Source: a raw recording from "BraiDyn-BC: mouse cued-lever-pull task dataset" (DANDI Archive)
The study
The collection pairs wide-field calcium imaging of mouse dorsal cortex with behavioural measurements over 15 sessions of learning a tone-cued lever pull for water, to ask how cortical activity relates to movement and learning. The same mice were also imaged at rest.

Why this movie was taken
It is a rest recording after training day 7, in a satiated, awake, head-fixed male (VGluT1-Cre::Ai162, 110 days old); no tones or rewards, lever free to pull. GCaMP6s in excitatory neurons reports population activity, not single cells, through intact skull. Left panel: blue-excited fluorescence, fixed contrast. Right: blue minus violet dF/F (blood-flow correction; some vessel signal remains), against each pixel's 25th percentile in the clip, -3.4% (black) to +20.2% (white). Olfactory bulbs at top, visual cortex at bottom, left hemisphere on the left. The clip is 59.4 s of a longer recording, 199 frames about 0.3 s apart, each averaging 9 raw frames, so faster changes are blurred. Scale not recorded. Lever pulls: 5.0-5.6, 20.5-20.9, 32.9, 58.3 s; lick contact 5.2 s. Load-sensor body movement (2 s means, 1 = session average) is highest at 10-12 s (3.2) and 20-22 s (2.1). Not chosen for content; may be uneventful.

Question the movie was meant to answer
How does activity across the dorsal cortex vary in space and time at rest, and does it relate to spontaneous movements?

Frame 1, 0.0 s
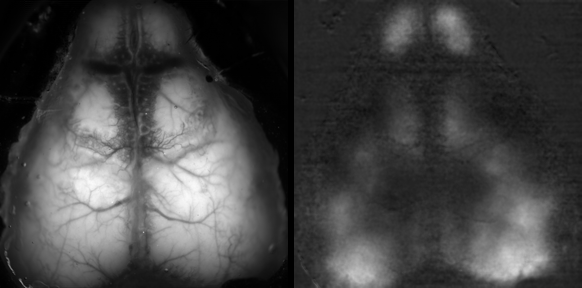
Excitatory neurons across both hemispheres report their pooled activity here: action potentials and synaptic input raise intracellular calcium, which GCaMP6s turns into fluorescence. Each point blends many cell bodies and much neuropil, and the sensor's slow decay stretches brief bursts. The raw fluorescence mostly maps expression, bone and overlying vessels, so the corrected signal is the better guide to activity. Anatomically, frontal motor areas lie behind the olfactory bulbs, somatosensory cortex lies laterally behind them, retrosplenial cortex flanks the midline, and visual areas occupy the back. In other mice at rest, callosal and thalamic connections keep matching areas of the two hemispheres correlated, while arousal and movement drive broad activity. The recording asks whether spontaneous movements do so here, without cues or rewards.

At the start, before the first listed lever pull, activity is regional rather than global. Posterior, probably visual, cortex is well above its own low baseline on both sides, extending further laterally on the right, and both bulbs are also raised. Medial frontal cortex is modestly elevated, with small paired lateral patches probably in somatosensory cortex, while central cortex stays near baseline. The rough symmetry fits coordinated hemispheres. Sniffing might explain the bulb signal and arousal or visual input the posterior one, but neither was measured; residual blood-flow signal may contribute.

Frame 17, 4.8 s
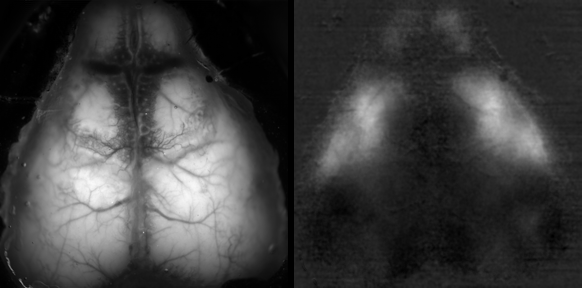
Activity shifts from the back of the cortex to its anterolateral edge, and does so before the first recorded lever pull. Posterior visual cortex fades steadily from the start, whereas the bulbs peak near 0.9 s and again near 1.8 s, so the two do not subside together. By 3.3 s most cortex is near its own low baseline, with only a faint frontal and midline rise. By 3.9 s, excitatory populations in matching anterolateral territories of both hemispheres are clearly active, and by 4.8 s they are stronger and extend as a band toward the lateral edge. The faint midline rise has gone, and medial and posterior cortex is low.

The band lies about where tongue-jaw motor and sensory cortex were mapped in other mice [PMC6859494], although bregma is only estimated here, and in this mouse's task sessions the same territory brightens as licking starts. Because it leads the pull at 5.0 s and lick contact at 5.2 s by about a second, it could reflect preparation, or mouth movements that missed the lick sensor. Its symmetry suits mouth movement better than a one-paw pull, but one event cannot establish cause.

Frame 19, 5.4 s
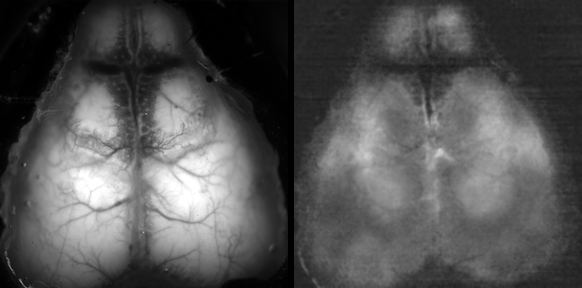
Activity spreads from the anterolateral band to most of dorsal cortex as the lever pull begins and the tongue touches the sensor. By 5.1 s, excitatory populations in paired areas on either side of the midline, probably limb and trunk somatosensory cortex, have risen from near baseline in both hemispheres. By 5.4 s they are stronger, visual areas have joined and both bulbs are higher. The anterolateral band has meanwhile dimmed, so this is not a uniform scaling up. Medial frontal patches rise least.

The sequence suggests an early, possibly mouth-related signal followed by a broad movement- or arousal-linked one. Limb sensory feedback and motor copies could contribute to the paired areas, and neuromodulators may broaden the response, though none was measured. The sharp midline and branching signals follow vessels, so residual blood or brain-motion signal probably adds to the rise, but the broad, symmetrical patches fit neuronal activity better.

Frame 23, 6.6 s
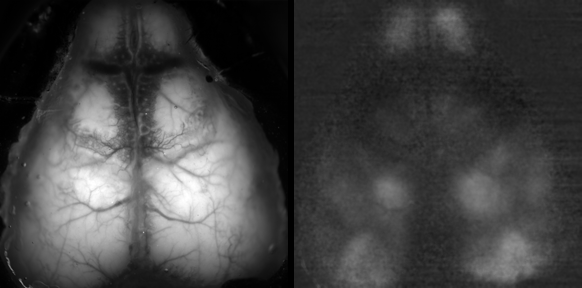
The broad response retreats from front to back as the pull ends at 5.6 s, leaving activity in separate sensory territories. Paired, probably limb and trunk somatosensory populations strengthen through 5.7-6.0 s while frontal cortex is already falling, then shrink to compact foci, larger on the right. Visual areas also outlast frontal cortex, and the bulbs peak at about 6.0-6.3 s before dimming. Sensory feedback from the limbs or a posture change probably sustains the somatosensory foci; sniffing could explain the bulbs, but neither was measured.

Anterolateral frontal cortex drops from clearly active at 5.7 s to below its usual low level at 6.3 s on both sides, then partly recovers by 6.6 s. GCaMP6s usually decays more slowly than this, so reduced excitatory firing may combine with residual blood-flow or motion signal. The sharp midline signal vanishes by 5.7 s while the patches grow, supporting brain motion or blood as its source and neuronal activity for the patches.

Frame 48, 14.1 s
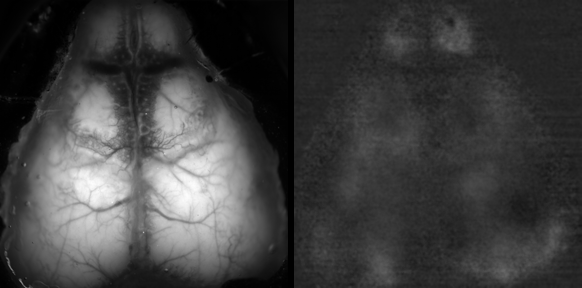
A second broad activation accompanies the strongest body movement of the clip, this time without a recorded pull or lick, and comes as two pulses. First, cortex falls quiet, with the bulbs and visual areas lasting longest: by 7.8 s signal in much of central and lateral cortex is below its usual low, and at 9.0 s the darkest sites include the paired somatosensory areas active at 6.6 s. Reduced firing could explain this, but so could delayed, incompletely corrected blood inflow.

The first pulse begins with a modest anterolateral rise at 9.3-9.6 s, spreads to most of cortex at 9.9 s and has nearly gone by 10.5 s. The second peaks at 11.7 s in limb and trunk, posterolateral and right visual areas and medial frontal strips, while anterolateral cortex stays near its low. Both bulbs reach the display ceiling from 10.8 to 12.0 s, so their peak is hidden. Bulb neurons follow the sniff rhythm even without odour [PMC7378796], so vigorous sniffing with the movement is plausible. Dark vessel lines show some residual blood signal.

The first pulse falls where body movement still averages 0.6 (8-10 s), so cortex may lead, but two-second averages cannot prove it. By 12.9 s the response has collapsed, and at 14.1 s only faint patches remain, including a right posterolateral arc.

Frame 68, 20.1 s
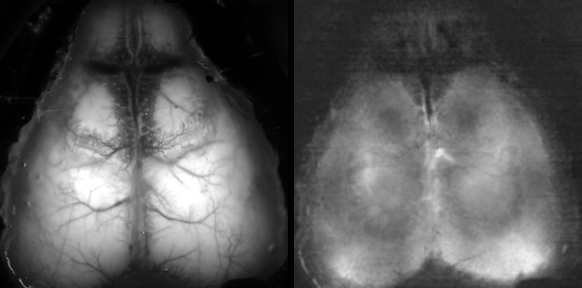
Another anterolateral-to-global sequence unfolds, this time ahead of the second recorded pull at 20.5 s. After central cortex falls below its usual low at 15.0 s, excitatory populations along both anterolateral edges, already faintly raised, strengthen by 17.1 s and extend laterally by 18.0 s. Right posterior, probably visual, cortex is active meanwhile, but its left counterpart is below its usual low at 17.1-17.7 s. A weak rise of both hemispheres comes at 18.6 s. The band then peaks near 11% at 19.5 s, and by 20.1 s activity covers both hemispheres, strongest in posterior visual areas, with paired frontal patches, by position probably whisker motor cortex, lagging.

A band peak within a second of the pull, as before the first, fits preparation. It had been building for over two seconds, however, and no lick was recorded, so jaw or other face movement that missed the sensor suits it as well. The global rise before the lever registers probably reflects arousal or body movement already under way. Sharp midline vessel signal indicates some blood or motion contribution.

The bulbs peak near 17.4 s but are low at 20.1 s, so they are not simply following this cortical rise.

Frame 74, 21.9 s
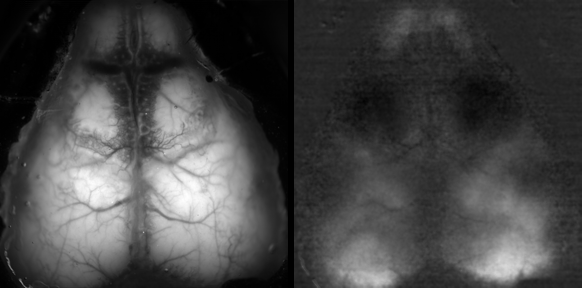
The second pull repeats the front-to-back retreat seen after the first, with visual cortex now the strongest and longest-lasting site. As the lever moves (20.5-20.9 s), paired, probably limb and trunk somatosensory populations strengthen while frontal cortex already falls. Posterior visual areas reach the display ceiling, first on the right and then on both sides, so their true peak is hidden. Limb feedback probably sustains the somatosensory foci; arousal, eye movement or visual input could drive the visual areas, but none was measured.

The bulbs rise from 20.4 s, stay high from 20.7 to 21.3 s and fade by 21.9 s, trailing the cortical spread; sniffing linked to the movement is a plausible cause.

Anterolateral frontal cortex falls below its usual low on both sides by 21.6-21.9 s, roughly a second after the lever stops, much as after the first pull. This recurrence suggests a consistent post-movement phase, either reduced excitatory firing or delayed, incompletely corrected blood inflow. Midline vessel signal is gone by 20.7 s, while the patches persist.

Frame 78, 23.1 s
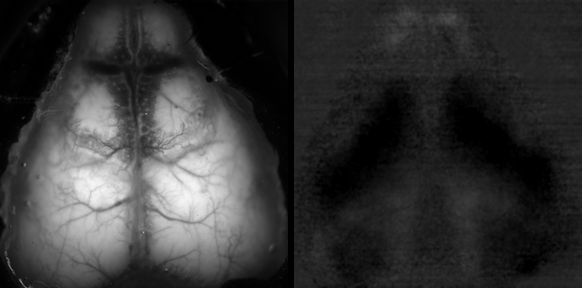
The second movement response now ends, and cortex moves into a deep trough that spreads from front to back. The frontal dip of 21.9 s extends by 22.5 s into matching oblique bands through lateral, probably face and whisker-related somatosensory cortex. By 23.1 s both bands reach the display floor, hiding their true depth. Visual populations fade over the same second, and their lateral parts are below their usual low by 23.1 s. Medial posterior territories, probably retrosplenial and neighbouring parietal cortex, briefly strengthen at 22.5 s and fade last.

Reduced excitatory firing after the movement, through inhibition or falling arousal, could produce this. Blood inflow lagging activity by a second or two could too, if incompletely corrected. The smooth, symmetrical bands lack obvious large-vessel outlines, but capillary blood could still contribute.

The bulbs brighten again at 22.2 s, then drop abruptly by 22.5 s, faster than GCaMP6s normally decays, so motion or residual blood signal probably contributes.

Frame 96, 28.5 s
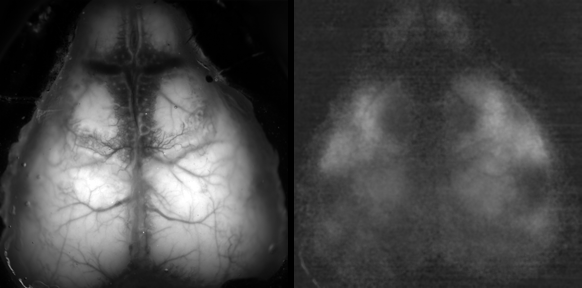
The anterolateral populations fire together again, this time with no recorded pull or lick and more than four seconds before the next pull. The trough first deepens in visual cortex, at the display floor by 23.4-23.7 s, then largely lifts by 24.0 s, lingering in lateral cortex. A faint, broad rise at 26.7 s gives way by 27.6 s to a strong band in both hemispheres. It peaks near 14% at 27.9 s, its largest rise so far, while cortex beside the midline stays near baseline and posterolateral cortex falls below its usual low. By 28.5 s the band has weakened and probable limb and trunk somatosensory areas rise modestly, repeating the earlier order.

This weakens pull preparation as the band's main cause. Body movement averages only 0.4 at 26-28 s, so a postural movement is unlikely. Unrecorded jaw or other face movement fits, and so does activity without movement: in other mice, anterolateral frontal cortex fluctuates strongly during quiet rest [PMC10592480]. Faint relief at the skull edge suggests slight motion, but cannot account for such smooth, paired territories.

In between, both bulbs peak alone near 24.9 s, possibly with sniffing, and small lateral and right frontal patches show that activity can also be local and asymmetric.

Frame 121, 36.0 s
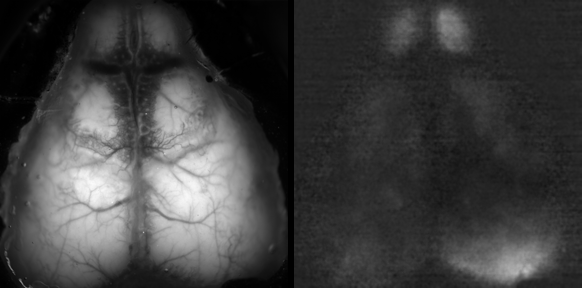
The event that opened with the 27.9 s band spreads further before it ends. By 28.8 s probable limb and trunk, posterolateral and visual populations are active over about two-thirds of cortex, and by 29.4 s frontal cortex is below its usual low while left visual cortex persists. This is a weaker front-to-back sequence without a pull. Paired posterior midline, probably retrosplenial, areas then activate nearly alone at 30.0 s.

The third pull (32.9 s) comes without the anterolateral band, so the band is not a necessary step toward pulling. Limb and trunk areas, visual cortex and bulbs rise at 31.5-31.8 s, over a second before it. By 32.1 s anterolateral and lateral cortex falls below its usual low without having just been active, which argues against delayed local blood inflow there. Limb and trunk areas then peak near 10% on both sides at 33.3 s, with the bulbs. Limb feedback probably contributes, but cannot explain the earlier rise.

A further broad activation at 35.4 s, with no pull and body movement averaging 0.7, engages medial frontal strips, posterior cortex and bulbs. By 36.0 s right visual cortex is strongly active with little on the left, the reverse of 32.1-32.4 s. Separate visual input to each eye or local spontaneous activity could drive such one-sided events.

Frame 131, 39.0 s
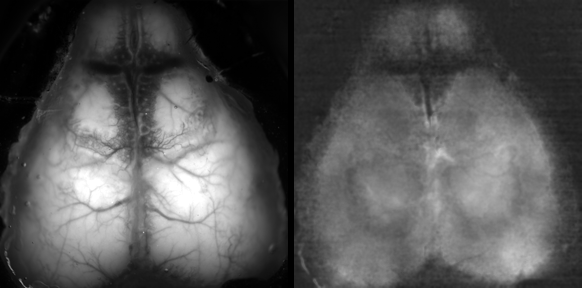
A third anterolateral-to-global sequence now unfolds without any recorded pull or lick, so lever movement is not needed for cortex-wide activation. Right visual activity fades by 36.9 s as lateral cortex falls below its usual low. Excitatory populations in paired strips beside the midline, probably retrosplenial and medial motor cortex, stay modestly raised, showing that medial and lateral networks can separate at rest.

By 37.5 s the anterolateral bands, paired posterior medial areas and right posterolateral cortex rise with both bulbs. Cortex falls by about half at 37.8 s and stays modestly active to 38.4 s, then both hemispheres activate together by 39.0 s, strongest in right visual and probable limb and trunk somatosensory areas. This looks like two pulses rather than one continuous spread.

The load sensor averages 1.4 over 38-40 s, above the session mean, so body movement that did not reach the lever, or arousal, probably drives the second pulse. Sharp midline vessel and skull-edge signals show that brain motion or blood adds to it, as near the first two pulls. The bulbs have not yet risen by 39.0 s, again not simply following cortex.

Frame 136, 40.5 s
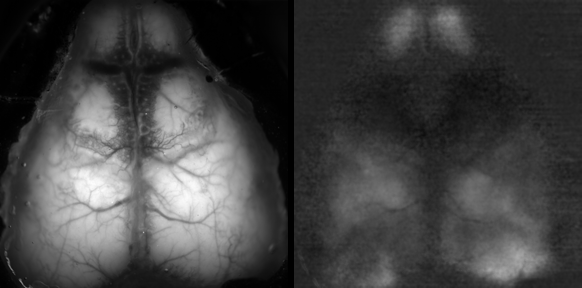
The third cortex-wide activation ends in the same front-to-back retreat seen after the first two pulls, so this sequence does not require a lever pull. Excitatory populations in paired, probably limb and trunk somatosensory areas strengthen to about 16% by 39.6 s while frontal cortex already falls. The right response is more extensive, with an anterolateral lobe, perhaps forelimb cortex, that fades by 40.2 s. Limb or postural feedback probably sustains these areas, since body movement is above average at 38-40 s (1.4) though the lever stays still; an internally generated arousal event remains possible. Midline vessel signal is largely gone by 39.3 s, supporting neuronal activity in the growing patches.

Visual populations peak around 39.6-39.9 s and outlast the rest, especially on the right. Frontal cortex is below its usual low by 40.5 s, again leaving reduced firing or delayed blood inflow as explanations.

The bulbs rise sharply by 39.3 s, peak near 39.9 s and fade by 40.5 s, so their dimness at 39.0 s was probably a short lag, as at the second pull, rather than independence from cortex.

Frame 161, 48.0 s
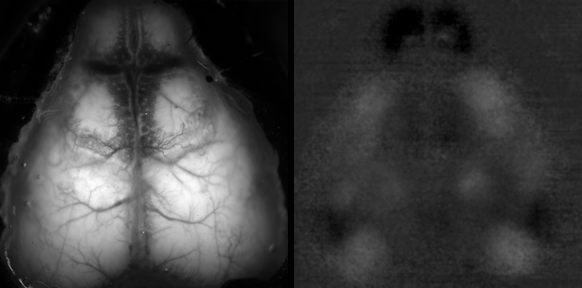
Cortex rebounds from its post-activation trough into two broad activations with different leading areas, again without a recorded pull or lick and with little body movement (0.4-0.6 at 42-46 s). By 41.7 s central, lateral and posterior cortex are far below their usual low; visual areas, among the most active sites at 40.5 s, are near the display floor. So steep a swing probably combines reduced firing with uncorrected blood inflow. Anterolateral patches are already faintly raised.

The first activation peaks at 43.8 s, led by paired strips beside the midline, probably retrosplenial and medial motor cortex. By 44.4 s excitatory populations in both visual cortices are strongest, with the anterolateral bands moderately active, while the paired limb and trunk areas stay low. The second, at 45.6 s, engages those areas, frontal and lateral cortex and the bulbs, but visual cortex has fallen. Visual areas therefore need not outlast the rest. No bright vessel signal marks the midline; arousal or small face movements probably contribute.

By 46.8 s only weak medial and posterior activity remains, and at 48.0 s bands, visual patches and a small right somatosensory focus are faintly active. Both bulbs are deeply low at 46.5-46.8 s and again by 48.0 s, perhaps from weaker sniff-driven input or residual blood signal.

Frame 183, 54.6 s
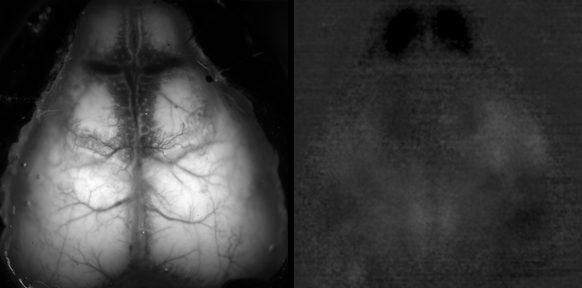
Another broad activation follows without a recorded pull or lick, and most resembles the one at 10-12 s. By 49.2 s, excitatory populations in medial frontal strips, lateral somatosensory and posterior cortex and both bulbs have risen, more extensively in right lateral cortex. The anterolateral territories, faintly active at 48.0 s, are now low. Body movement averages 1.7 at 48-50 s, well above the session mean, so here, as at 10-12 s, movement without lever use accompanies medial frontal, posterior and bulb activity; arousal or whisking could contribute. Dark vessel lines again suggest some blood signal.

By 50.1 s medial frontal activity fades while posterolateral patches persist and the bulbs stay near 17% until 50.4 s, fitting a sniffing bout that outlasts the cortical response. By 51.3 s visual cortex is at the display floor on both sides, yet the midline strips, probably retrosplenial and medial motor, stay modestly raised, the medial-lateral split seen at 36.9 s.

Weak paired frontal, then lateral, activity follows. By 54.6 s the bulbs are deeply low while cortex is merely quiet, so they also vary independently of it.

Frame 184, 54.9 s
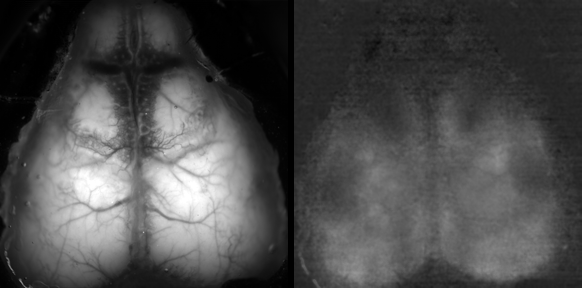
Another broad activation starts abruptly, more than three seconds before the next recorded pull and without a lick. Within one 0.3 s step, excitatory populations in both hemispheres rise together from a quiet state, most strongly in posterior visual cortex, in probable limb and trunk somatosensory areas with a compact right focus, and in strips beside the midline. Lateral, probably whisker-related, cortex and paired frontal patches lag. Apart from weak lateral activity at 54.6 s, stronger on the right, no strong anterolateral band comes first, so the band is not required for a broad response.

GCaMP6s can rise this fast when many neurons fire together, and the midline shows no bright vessel signal, so neuronal activity is the better reading. Arousal or a small movement probably drives it.

Both bulbs climb from the display floor to near baseline in the same step. Shared arousal or a sniff could explain this, but so large a jump may include motion or blood signal.

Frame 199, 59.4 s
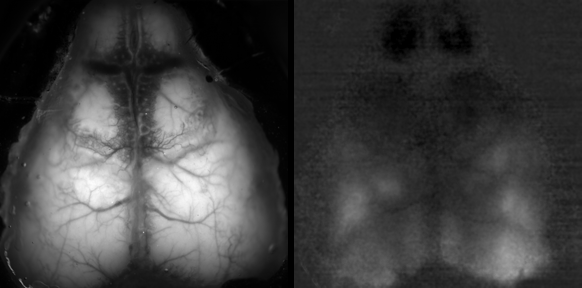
The fourth pull (58.3 s) rides on a broad activation that begins over a second earlier, so lever feedback cannot have started it. The preceding event first breaks up: by 55.8 s the surrounding sensory areas stay active while lateral, probably whisker-related, cortex is low in both hemispheres, and by 56.4 s visual activity, larger on the left, is the main remainder. Visual cortex never returns to baseline between the two events. Excitatory populations in medial frontal strips, posterolateral and visual cortex rise by 57.0 s and spread by 57.9 s, with no distinct anterolateral band. Body movement averages 1.2 at 56-58 s, so arousal or postural movement probably leads.

By 58.8 s, visual, limb and trunk areas and posterolateral foci, perhaps posterior whisker or higher visual cortex, are strongest. The limb and trunk response is larger on the left (13 against 9%), the side receiving input from the right limbs, which fits feedback adding to the later part. By 59.4 s frontal cortex is slightly below its usual low while those foci and right visual cortex persist, repeating the front-to-back retreat.

The bulbs swing from floor to bright (56.4-57.0 s) and back (58.8-59.4 s). Sniffing may contribute, but falls this fast suggest motion or blood signal too, weakening purely neural readings of earlier bulb changes.

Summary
Excitatory neurons across the dorsal cortex fire in shifting regional groups, usually matched across hemispheres, probably through callosal and shared thalamic input. GCaMP6s pools and slows this activity. Cortex alternated between quiet or regional states and about a dozen broad activations, peaking around 5.4, 9.9, 11.7, 20.4, 33.3, 35.4, 39.3, 43.8, 45.6, 49.2, 54.9 and 58.8 s. Three (5.4, 20.4, 39.3 s) engaged nearly all of it, with some vessel or motion signal at their onsets.

Anterolateral populations, by position probably tongue-jaw motor and sensory cortex, were active before all three (4.8, 19.5, 37.5 s) and most strongly at 27.9 s (14%), before a weaker spread. Activations at 33.3, 35.4, 49.2, 54.9 and 58.8 s lacked a strong band beforehand. Several ended front to back: frontal areas fell first, while limb and trunk somatosensory or visual areas persisted. Deep troughs followed at 23.4 and 41.4 s, probably mixing reduced firing with uncorrected blood inflow. The bulbs sometimes rose with cortex and sometimes varied alone.

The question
Partly answered. Resting activity is clearly structured, and much of it follows body movement. Across two-second bins, load-sensor movement correlates with mean cortical signal (r = 0.61), limb and trunk cortex (0.65) and bulbs (0.72), but not anterolateral cortex (r = -0.01). Two other resting mice show the same map, with limb, trunk and bulb signals following movement and anterolateral cortex not, although their whole-cortex correlations are weaker (0.39, 0.10). All four pulls fell within or beside broad activity, which began before the lever moved at 20.1, 31.5 and 57.0 s, so lever feedback cannot start every event. Activations at 11.7, 39.3 and 49.2 s had body movement without a pull; those at 35.4, 43.8, 45.6 and 54.9 s had neither a pull nor above-average movement. No face or pupil measure was available, so cause remains unresolved.

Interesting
1. The anterolateral populations form a tightly bilateral unit (left-right r = 0.97) independent of body movement. The same sites rise at lick onset in this mouse's task sessions, and their position fits tongue-jaw cortex mapped elsewhere [PMC6859494], so jaw movement is plausible at 27.9 s. Yet in other mice this cortex fluctuates strongly during quiet rest [PMC10592480]. The recurrence is clear; the meaning is uncertain. Face video aligned to the imaging, then silencing the area, would test it.

2. Frontal cortex repeatedly falls below its usual low while posterior areas remain active (21.9, 29.4, 32.1, 40.5, 59.4 s). At 32.1 s this came before a pull and without preceding frontal activity, so neither post-movement inhibition nor delayed local blood inflow explains every case. I am confident of the order, not the mechanism. Electrode recordings, or the same imaging in mice with a calcium-insensitive fluorophore, would separate them.

3. Visual cortex can activate mostly on one side, left-dominant at 32.1 s and right at 17.7 and 36.0 s, and is less symmetrical overall (r = 0.84). In other mice visual cortex is less symmetrical at rest than in locomotion [PMC10592480], so local spontaneous activity is plausible; separate input to each eye could also explain it. Confidence is moderate, with few events. Eye tracking with recordings in light and complete darkness would distinguish these.

